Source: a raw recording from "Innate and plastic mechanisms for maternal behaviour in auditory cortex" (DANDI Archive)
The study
Mouse pups away from the nest emit ultrasonic distress calls, and virgin females can learn to retrieve them while co-housed with a mother and litter. The authors imaged calcium in excitatory or inhibitory auditory cortex neurons of female mice during pure tones, recorded pup calls and calls morphed in tempo, to ask how much call sensitivity is innate and how experience and oxytocin shape it.

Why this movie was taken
It is one of many recordings and was not chosen for its content. This pup-naive virgin was imaged at baseline, before co-housing, while calls with altered inter-syllable intervals were played. The session label includes 61f, listed as a prototype call; its numbers probably code the morphs, but this is not stated. Sound times are not stored. One grey panel shows in vivo two-photon imaging of a calcium indicator (type not recorded) in excitatory neurons; a cell brightens as calcium rises with firing. Raw rate 3.9 frames per s; the clip covers 58.62 s (raw frames 1507-1740 of 2020). It is a 5-frame (1.3 s) running mean, smoothed, at fixed contrast, so brief events are blurred. Motion and bleaching are uncorrected; residual flickering grain is photon noise. Scale and orientation are unknown.

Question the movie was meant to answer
Which excitatory neurons, if any, change brightness while tempo-morphed pup calls are played to a pup-naive female, and when?

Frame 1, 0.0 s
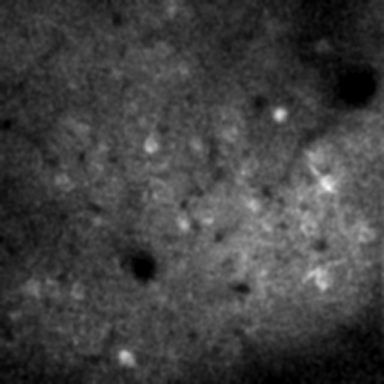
This is a patch of auditory cortex in a living, pup-naive virgin female, where excitatory neurons carry a calcium indicator. When such a neuron fires, voltage-gated channels admit calcium, the indicator brightens within a fraction of a second, and the signal outlasts the spikes as calcium is buffered and pumped out. Thalamic and intracortical inputs carry sound to these cells, while local inhibition, unlabelled here, limits how many fire; in other auditory cortex recordings, responses are typically sparse and variable from trial to trial. The experiment asks whether any of these cells already follow pup-call rhythm before maternal experience, by changing the gaps between syllables.

At this moment most somata are barely brighter than the surrounding neuropil, the mesh of labelled dendrites and axons, which suggests low resting calcium. A few stand out: compact, filled bodies, a soma with a stout process, probably a dendrite, and a fainter ring-like cell whose nucleus seems to exclude indicator. One frame cannot say whether the bright ones are firing or simply hold more indicator, or are filled and unhealthy. The round black holes are probably blood vessels crossing the plane, and the dim margins probably reflect uneven expression or overlying vessels. Brightness changes over time will be the real test.

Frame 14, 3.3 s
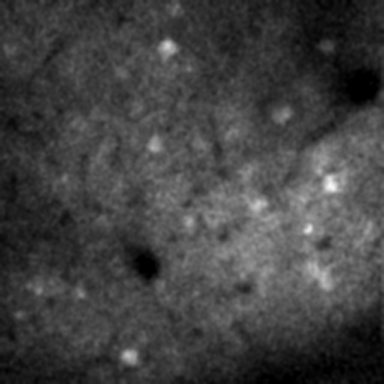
Two excitatory neurons fire within the first second. The cell with the stout process brightens from its soma out along that process, and a thinner neurite on its far side also emerges, peaking near 1.0 s and then fading over the next second or two. That fast rise and slower fall fits a burst of spikes that invades the dendrites, followed by calcium clearance, so this cell is healthy and active rather than merely overfilled. A second, distant soma, nearly lost in neuropil at the start, lights up by 0.5 s and stays bright, suggesting continued firing or slower clearance. Most other cells stay flat, so activity is sparse. Without sound times, call-driven and spontaneous firing look alike.

By 3.3 s the tissue has shifted sideways and probably in depth: vessels change outline, the stout process vanishes and a compact soma softens. The new bright spot near the ring-like cell may therefore have moved into the plane rather than fired.

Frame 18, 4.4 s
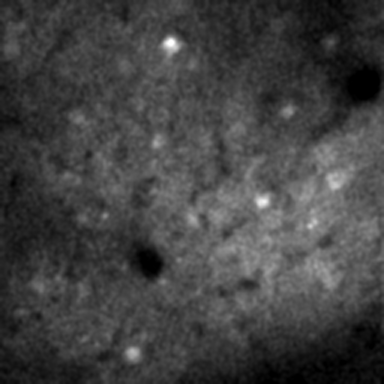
No neuron clearly starts to fire because of its own inputs here; the cortex keeps moving, carrying a different slice of cells through the imaging plane. Neurons and vessels shift together between about 3.3 and 4.4 s, further from where they began rather than back, and then nearly hold still. The compact soma that had softened does not recover. A different soma, right of centre, roughly doubles its contrast against the neuropil by 4.1 s, while the bright spot near the ring-like cell splits into two small puncta. Dark vessel profiles elongate or emerge.

Vessels carry no indicator, so their simultaneous change points to tissue movement, probably the animal shifting or bracing, rather than calcium. The running mean would stretch an abrupt jump into this gradual change. The splitting of the spot strengthens the earlier suspicion that it had moved into the plane, perhaps as a neurite cut at changing levels. The soma right of centre and the upper isolated soma, which also brightens, could both have fired, but the movement hides how much of each rise is calcium. Most other neurons remain quiet.

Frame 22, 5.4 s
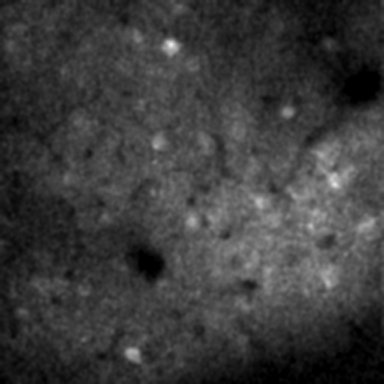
The imaging plane appears to slip to a different depth again, so these changes mostly reflect which parts of the cortex are in focus rather than a new burst of firing. From 4.9 s the unlabelled vessels change outline: the two large ones broaden, a streak-like small one becomes round, and a dark profile emerges beside the compact soma. Meanwhile that soma fades, a cell nearer the large vessel resolves into a small bright body with two diverging processes, probably dendrites, and an elongated structure appears further along.

The fading alone could be calcium clearance, and the branched cell could have fired, since spikes can carry calcium into dendrites. But neither explains the vessels, and some labelled structures dim while others sharpen, as expected from a depth shift. The isolated somata stay bright with little sideways displacement, probably because they extend through both depths. No call response can be claimed here.

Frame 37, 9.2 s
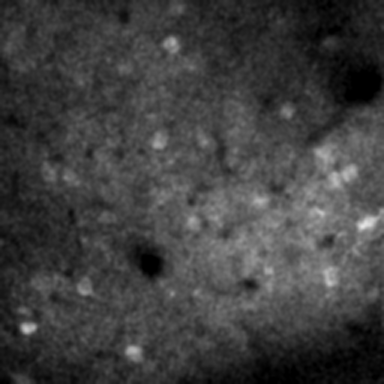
Near 9 s, at least one excitatory neuron probably fires. The elongated cell at the tissue edge beyond the paired somata dims until about 7.2 s, recovers, then brightens sharply between 8.7 and 9.2 s. The large vessels hold nearly the same outlines over that last step, so a calcium rise from spikes fits better than movement. A soma in the vessel-poor region far from it and the isolated upper soma also brighten then, both ring-like, as if indicator were excluded from the nucleus. Fine neurites emerge too, so a small depth shift may contribute. Shared input, including a call, could recruit these cells together, but sound times are missing.

The upper soma had faded after 5.4 s, through calcium clearance, loss of focus or both. Another soma appears by 6.1 s and stays bright for three seconds; it may be firing repeatedly or have entered the plane as the large vessel changed shape. The supposed branched cell now resolves into two adjacent somata, so the earlier reading of one of its "dendrites" was probably wrong.

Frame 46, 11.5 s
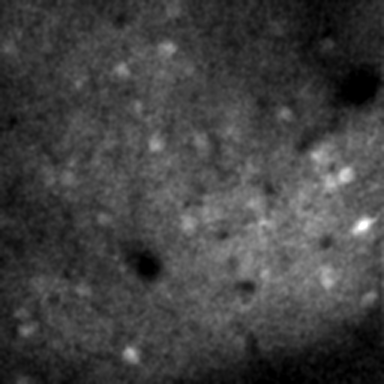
The elongated excitatory neuron at the tissue edge almost certainly fires a burst. Its soma and the process running outward keep brightening until about 9.7 s while the nearby vessels barely change, which strengthens the earlier reading of a real calcium rise. The soma stays very bright through 11.5 s, outlasting the smoothing, so spiking probably continues or calcium clears slowly. A thin neurite below it, seemingly reaching toward the ring-like soma, is clearest near 9.7 s. It may be a dendrite of the firing cell, but that connection is not resolved.

From about 10.2 s the cortex slips in depth and sideways. Vessels shift together, the elongated vessel near the active cell becomes round, and a new dark profile appears at the lower margin. The neurite's loss, the fading of the compact lower soma, and a soma emerging near the upper one therefore probably reflect focus. One of the paired somata brightens by 11.5 s, but firing and movement cannot be separated.

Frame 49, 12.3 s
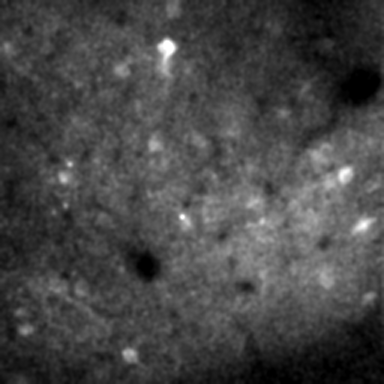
An excitatory neuron in the upper tissue fires, probably a strong burst. Its soma, only moderately bright at 11.5 s, nearly saturates by 12.3 s together with a stout, tapering process and finer neurites around it, probably dendrites that the spikes invade. The running mean could turn one abrupt burst into this steady climb. It is the distant soma that lit up in the first seconds, not the stout-process neuron of 1.0 s, which lies across the tissue.

The rise is not isolated. The brighter paired soma, a far-left soma and several dimmer somata in the upper and left tissue brighten within about the same second, puncta appear on a central soma, and the neuropil brightens by roughly 15% in the upper-left tissue, less toward the edge neuron. Shared input could drive such a broad, brief rise, and this is the nearest thing to a population event so far. But the cortex was still shifting sideways and in depth until about 12 s, so refocusing could produce part of it. The upper neuron's rise is too large for refocusing alone to be likely; the weaker cells and the neuropil remain uncertain. The edge neuron dims, consistent with calcium clearance. Whether a call drove any of this remains unknown.

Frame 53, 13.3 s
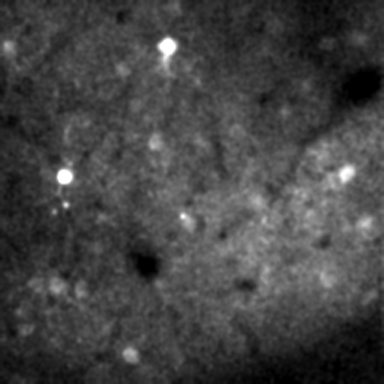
The far-left excitatory neuron, a weak candidate at 12.3 s, now almost certainly fires a strong burst. Its soma brightens at each step until it saturates the display, while the nearby large vessel barely moves. The running mean could turn one abrupt calcium rise into this ramp. By 13.3 s a thin neurite emerges below it, heading toward two puncta; these may be swellings on that neurite. The punctum above fades as the soma brightens, so it probably belongs to another cell or leaves focus.

The upper neuron stays saturated while its process narrows and dims from about 12.8 s. Thin dendrites often clear calcium faster than somata, but refocusing could contribute: from 13.1 s a long neurite in the lower tissue fades as somata near it sharpen. The elongated edge neuron keeps dimming, consistent with calcium clearance. The left neuron's rise lags the upper one's, so they are not strictly synchronous, though both could follow different syllables or fire spontaneously.

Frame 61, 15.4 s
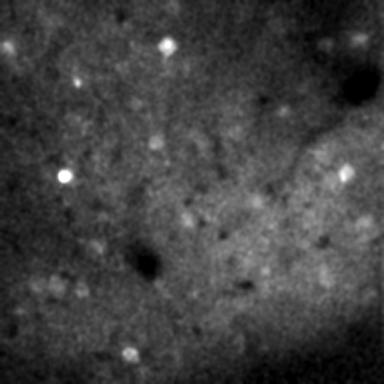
The upper excitatory neuron is now recovering from its burst, probably because its spiking has slowed and calcium is being buffered and pumped out. Its dendrite-like process fades first, mostly by 14.3 s, and its soma drops visibly below saturation by 15.1 s. Thin processes have more membrane per volume, so faster clearance there is expected. The brighter paired soma peaks near 14 s and also begins to fade. The far-left neuron stays saturated, so its calcium remains high, though continued firing and slow clearance look the same at this display limit. Its neurite and the two puncta fade by about 15 s.

The imaging plane is much steadier now than before 13 s, so calcium explains most of these changes, including the fading of the punctum on the central soma. Other cells start as these recover. A soma beyond the large upper vessel, nearly invisible at 12 s, brightens to a peak near 14.5 s and probably fires. A small bright body appears in the upper-left tissue between 14.6 and 15.1 s and brightens further by 15.4 s; with the plane steady, it is more likely an active neurite, or the cap of a firing soma, than something drifting into focus. Activity is staggered, with no population-wide response evident.

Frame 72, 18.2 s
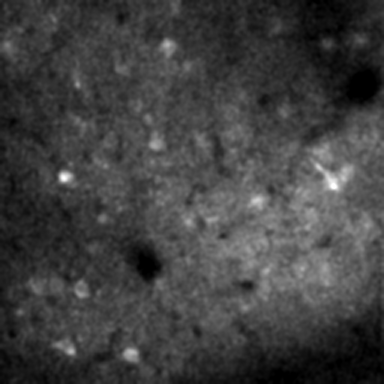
Two more excitatory neurons probably fire, over a second apart, while earlier responders recover. A lower-left soma, dark at 15.9 s, appears by 16.4 s, brightens until about 17 s, then dims slightly. Its triangular shape suggests a pyramidal cell body with the base of a dendrite. Nearby vessels barely change, favouring a calcium rise over refocusing.

On the right, one soma fades steadily until 17.2 s. A neighbour then emerges by 17.7 s and is much brighter at 18.2 s, together with a straight, tapering process, probably a dendrite invaded by spikes. The adjacent vessels nearly hold their outlines, so a burst is likely, though a small depth shift may help reveal the process. A more central soma brightens modestly at the same time.

The far-left neuron finally drops below saturation at about 18 s, consistent with slowed spiking and calcium clearance. The small upper-left body fades into a thin streak, favouring a neurite over a soma cap. Activity remains sparse and staggered, with no identifiable call response.

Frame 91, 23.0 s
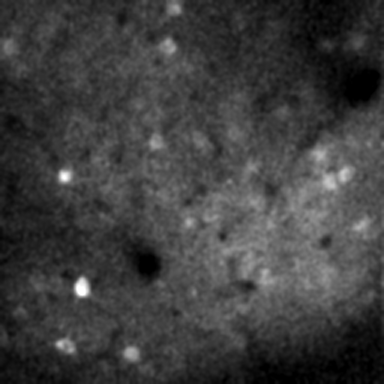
A lower-left excitatory neuron fires what is almost certainly a strong, probably sustained burst. Its soma, a dim ring at 18.2 s and still dim at 18.9 s, begins brightening by 19.7 s, rises steeply by 20.5 s and saturates by 21.5 s, while the large vessel beside it barely changes. The ring fills in as the display saturates, so this says nothing about indicator entering the nucleus. By 23.0 s the cell narrows and its lower part dims, the first sign of calcium clearance, though refocusing could contribute.

Two other cells on this side rise over the same seconds. The triangular soma dims to 18.9 s, then climbs to a peak near 20.2 s that is clearly higher than its first one at 17 s, so a second burst fits better than a return to focus; the steady bottom soma supports this, though puncta near 18.9 s hint at a slight slip. The far-left neuron brightens again from 18.9 to 21.5 s, and the soma beyond the large upper vessel peaks again at 20-22 s. Shared input could recruit several of them.

On the right, the tapering process fades from 19.7 s, consistent with clearance. From about 22 s small vessels change outline, so the rounded somata and the upper-edge soma that are clearer by 23.0 s may simply have drifted into focus. Most other cells stay quiet, and no call response can be identified.

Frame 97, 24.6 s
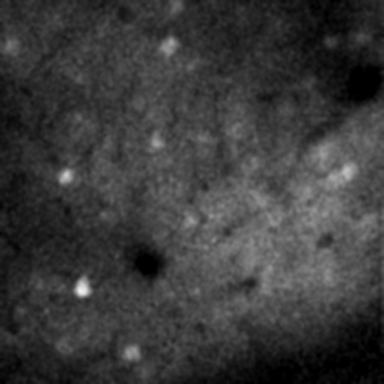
The cortex drifts slowly to a slightly different depth, and no neuron clearly starts a new burst. The paired somata on the right lose the gap between them and look like one elongated body by about 23.8 s, while the edge neuron and the triangular lower-left soma fade. Unlabelled vessels change at the same time: a small round one in the centre smears into a faint streak, and the one near the edge neuron broadens. That points to changing focus more than to a shared fall in firing.

The lower-left neuron that burst near 20 s falls below saturation, its soma still bright but its tapered upper end, probably the base of a dendrite, dimmer. The far-left neuron fades further too. The large vessel between them changes little, so calcium clearance after the bursts probably contributes, though defocus cannot be excluded. The bottom and upper isolated somata stay nearly steady, so the loss of signal is not uniform. Still no call response can be identified.

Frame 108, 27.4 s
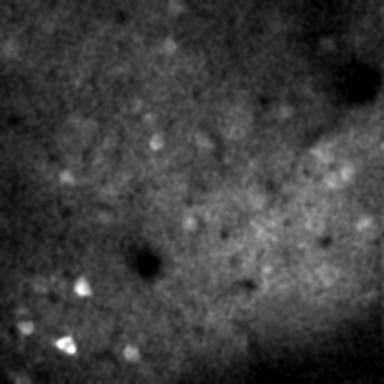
Three neighbouring excitatory neurons in the lower-left tissue fire nearly together, the clearest local co-activation so far. The triangular cell, a faint ring at 26.4 s, brightens steeply by 26.9 s and saturates much of its soma by 27.4 s. A darker centre persists, probably the nucleus excluding indicator, which suggests a healthy cell. A soma to its left emerges over the same second. The neuron that burst near 20 s keeps fading until about 26.1-26.4 s, as calcium clears, then brightens again, suggesting renewed spiking.

The large vessel nearby barely changes and the bottom soma stays steady, so calcium entry explains these rises better than refocusing. Small vessels do sharpen on the right from about 26.1 s and near the active cells by 27.4 s, so a slight depth shift may add to them. Shared input, possibly a call, or local recurrent excitation could recruit the trio; the running mean hides their exact order. The far-left and upper isolated somata dim instead, so activation is not tissue-wide.

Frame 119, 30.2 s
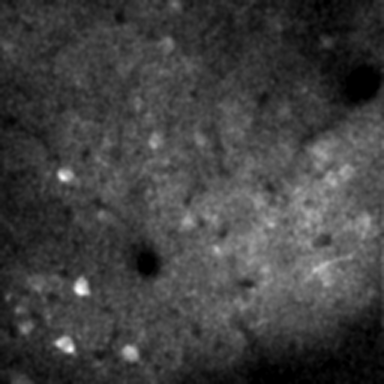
The three lower-left excitatory neurons pass their shared peak near 27.9 s and then diverge. The leftmost fades almost to a faint body by 30.2 s, while the triangular cell stays saturated past 28.7 s before dimming. Nearby vessels change only modestly, so calcium clearance after a brief burst fits the first cell; the second had a larger calcium load or kept spiking. The third dips by 28.4-28.7 s and brightens again by 29.7 s, possibly through renewed spiking, though its outline changes slightly, so refocusing could contribute. They therefore share an onset more than a time course.

The far-left neuron, quiet at 29.2 s, probably fires again: its soma brightens by 29.7 s and more by 30.2 s, about two seconds after the trio's peak.

On the right, a long, thin neurite emerges only at 30.2 s, as a nearby small vessel broadens and dulls. A dendrite entering focus is at least as likely as calcium invading one. No call response can be assigned.

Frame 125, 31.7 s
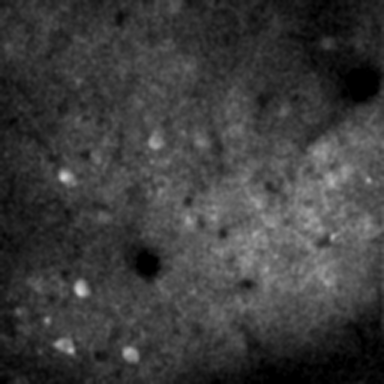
The lower-left excitatory neurons are clearing calcium, and the imaging plane moves only slightly, less than in the earlier slips. The triangular cell dims steadily and its darker centre returns, the neuron above it falls below saturation, and the small soma to the left keeps fading as it has since 28 s. With the bottom soma only slightly dimmer, clearance fits these falls better than defocus. The far-left neuron peaks at about 30.7 s and then dims. Its outline changes as it does so, but the rise and fall is large for a small movement, so a second burst remains likely.

The long right-hand neurite stays bright until about 31.0 s and is almost gone by 31.7 s. It follows the same course as the curved neurite seen beside the ring-like cell in the first seconds, so it is probably one dendrite that shows up repeatedly. A brief calcium rise smoothed by the running mean would look the same as a brief crossing of the plane, and small sideways movement accompanies it, so its visibility cannot separate the two. Two puncta emerge by 31.5 s, one beside a vessel. These are probably neurite cross-sections or varicosities, either active or newly in focus. No clear new firing or call response appears.

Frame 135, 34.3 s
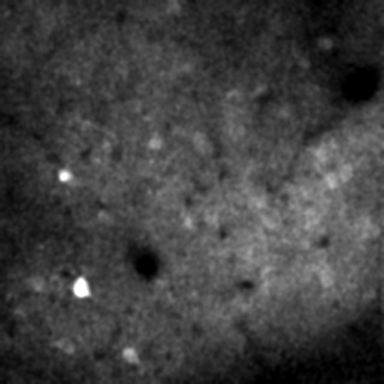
Two excitatory neurons on the left almost certainly fire again, roughly a second apart. The far-left cell brightens from 32.3 s, saturates its soma by about 33.0 s, and has begun to shrink back by 34.3 s as calcium starts to clear. The lower-left cell that burst near 20 s keeps dimming until about 32.5 s, then rises steeply from 33.0 to 33.5 s and is fully saturated by 34.3 s. The large vessel between them barely changes, and neighbouring somata fade meanwhile, so calcium entry through spiking fits better than refocusing. The far-left cell trailed the lower-left group near 30 s but leads now, which argues against a fixed firing order, if that earlier rise was real.

The triangular cell fades to a faint body without rejoining, so the earlier trio is not a unit that always fires together. The puncta on the right vanish by about 33.5 s. Another between the two active cells lasts only about as long as the running mean, so it may be a single-frame event or a brief plane crossing. Neither rise can be tied to a call.

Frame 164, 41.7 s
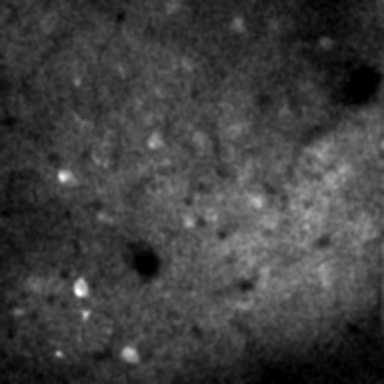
The two left excitatory neurons mainly recover from their bursts, and no new burst as strong as those follows. The lower-left cell drops out of full saturation within about 2.5 s, then stays moderately bright from about 38 s to 41.7 s. A quick fall to a raised plateau suggests that intense spiking stopped and residual calcium cleared slowly, or that sparse firing continued. The far-left cell dips, brightens at 36.9 s, fades until 40.4 s and partly recovers by 41.7 s. The nearby large vessel barely changes, so the 36.9 s rise is probably renewed spiking. One of two adjacent central somata brightens then too and fades only over the following seconds; shared input could recruit both. The triangular cell brightens faintly near 35.2 s and is quiet from about 37 s.

In the last 1.5 s two puncta in the lower-left tissue appear together, as a soma near the upper edge brightens, from about 40.2 s, and a soma right of centre stands out. The plane is steady here, with no jump like the earlier slips, so brief calcium rises in one or more neurites and in the upper-edge neuron fit at least as well as refocusing. Near-simultaneous onset in separate places could mean shared input, but a very small movement cannot be excluded. No response can be tied to a call.

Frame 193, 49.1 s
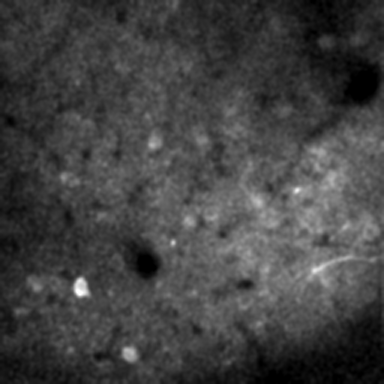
The lower-left excitatory neuron fires again after a long recovery. Its soma fades steadily from 41.7 s to a dull grey by 46.6-47.9 s, as calcium clears and spiking stays low, then nearly saturates by 49.1 s. The large vessel beside it barely changes and the bottom soma stays steady, so a new burst is almost certain. The far-left neuron instead keeps dimming into a faint, uneven body, so the two neurons, both bright at 41.7 s, are not locked together.

The soma beyond the upper vessel emerges by 43.0 s, is brightest around 44.3-45.6 s, then fades, while its neighbour changes little. That probably reflects a bout of firing. The right-hand neuron with the stout process brightens modestly between about 46.4 and 47.6 s, with part of its process visible, in the same place as near 1 and 18 s. Nearby tissue looks unchanged, so it has probably fired again, more weakly.

The curved neurite on the right returns from about 48.1 s, as the lower-left soma rises, and peaks near 49 s, with a sharp punctum in the tissue above it. It keeps the course it had at 0-3 s and near 30.5 s, so it is one recurring process. Spikes could be filling this dendrite with calcium, but a slow drift of the plane may help reveal it. The lower-left puncta are gone by 43.0 s, so they were brief. Without sound times, none of this can be tied to a call.

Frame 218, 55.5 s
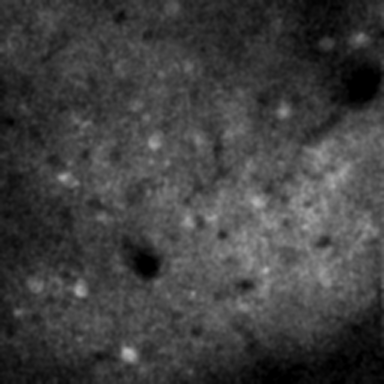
The lower-left excitatory neuron winds down after its burst. Its soma is still bright until about 51.2 s, then falls to moderate grey by 55.5 s, while the bottom soma and the large vessel between them stay nearly steady, so slowed spiking and calcium clearance fit best.

The curved neurite is almost gone by 50.2 s, returns as a faint trace at 51.2 s and is lost by 52.2 s. Short neurite segments elsewhere, below the lower-left neuron and near the lower margin, come and go over the same period. Neurites in separate places changing together suggests small depth shifts more than a dendritic calcium event, though brief spiking remains possible.

By 55.5 s two somata near the upper vessel brighten within about a second, and the far-left neuron brightens modestly. Nearby vessels change little, so these cells probably fire, perhaps through shared input, but slight refocusing cannot be excluded. Most other neurons stay quiet, and a call cannot be identified as the trigger.

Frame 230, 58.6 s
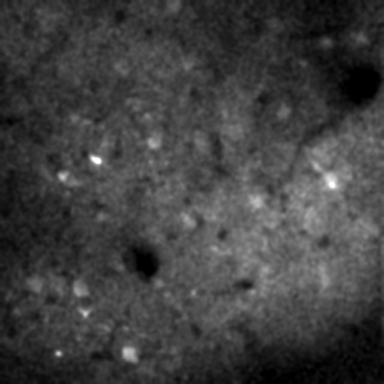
The right-hand excitatory neuron with the stout process probably fires a burst as the clip ends. Its soma and straight process, probably a dendrite invaded by spikes, emerge by 57.6 s, brighten sharply by 58.1 s and stay bright at 58.6 s. A small vessel below it shrinks over the same second, so a slight depth shift may help reveal the process, but the surrounding tissue is otherwise steady and a calcium rise explains the intense soma better. Its position and process match the cell active near 1, 18 and 47 s, so one neuron has probably fired repeatedly.

In the upper-left tissue, a compact body appears by 58.1 s and partly saturates by 58.6 s: an active neurite, or the cap of a firing soma. Two lower-left puncta emerge alongside it, at the same two places where a pair appeared near 41.7 s and again at the same moment as each other. With no plane slip detectable either time, they probably belong to one active neurite, or to neurites sharing input, rather than to a chance refocus, though a very small movement remains possible.

The two somata near the upper vessel fade, probably through calcium clearance, while the upper neuron that burst near 12 s stays dim. Firing thus stays sparse to the end; without sound times, none of it can be called a response to pup calls.

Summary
Excitatory neurons in auditory cortex integrate thalamic and intracortical input. When they spike, calcium enters, the indicator brightens quickly, and the signal fades as calcium is buffered and pumped out. Here a small minority of cells fire, several of them repeatedly and mostly at staggered times, while most somata stay near the neuropil level. A right-hand neuron with a stout process is active near 1.0 s, at 17.7-19 s, weakly at 46.4-47.6 s and at 57.6-58.6 s. The edge neuron fires at 8.7-9.7 s, an upper neuron by 12.3 s and one of the paired somata at 11-14 s. The far-left neuron fires at 12.0-13.3 s and brightens again near 21, 31, 33 and 37 s. A soma beyond the large upper vessel peaks near 14.5, 21, 44.5 and 56 s. The lower-left neuron fires at 19.7-21.5, 33.0-34.3 and by 49.1 s, and the triangular cell near 17, 20 and 28 s. Three lower-left neighbours rise together at 26.4-27.9 s, then diverge. Thin processes often dim before somata, which fits faster calcium clearance. The tissue moves sideways and in depth at about 2.3-5.5, 10-12.5 and 22-27.5 s, which leaves some apparent firing uncertain; after 28 s it is much steadier, with only small or slow drift.

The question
The movie answers this partly. It shows which neurons change brightness and when. The strongest cases, large rises in a nearly steady plane, are the stout-process neuron (17.7-19 s), the triangular cell (16-17 and 19-20 s), the lower-left neuron (19.7-21.5, 33.0-34.3 and by 49.1 s) and the far-left neuron (32.3-33.0 s). The edge neuron (8.7-9.7 s), the upper neuron (11.5-12.3 s), the far-left neuron's first burst (12.0-13.3 s) and the trio (26.4-27.9 s) are also convincing by size, but the last three began during or just after tissue movement. The nearest thing to a population event comes at about 11.5-13 s, when several somata rise within about two seconds and the upper neuropil brightens by roughly 15%; movement at the same time leaves open how much of it is calcium. The movie does not show that pup calls caused any of this: sound times are missing, there is no silent comparison, and the running mean blurs syllable-scale timing. Tempo preference and innate call sensitivity cannot be judged.

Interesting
1. Three lower-left neighbours share an onset near 27 s, while little else changes, but the triangular cell does not rejoin at 33-34 s. It and the lower-left neuron also rise over the same seconds near 20 s. This could mean a flexible local group with shared input. I am fairly sure of the co-activation, unsure of its cause. Test: correlate motion-corrected traces over many trials, with and without sound, against distance.

2. The stout-process neuron is active four times, near 1, 18, 47 and 58 s, always in the same place and with the same process direction. A curved neurite on the right likewise returns along one course, clearly at 0-3, 30.5 and 49 s. These are probably the same cell and the same dendrite firing at irregular intervals, although small depth changes can add to what is seen. Test: align their onsets with the sound log, and use volumetric imaging or a calcium-independent second label.

3. The bottom soma stays bright throughout while its neighbours fluctuate, and it is similarly bright in another recording of the same field in this mouse. It could have high resting calcium, steady firing, or excess indicator. I am confident that it is persistently bright, not of the reason. Test: targeted electrical recording, lifetime imaging of calcium, and checking whether indicator fills the nucleus.

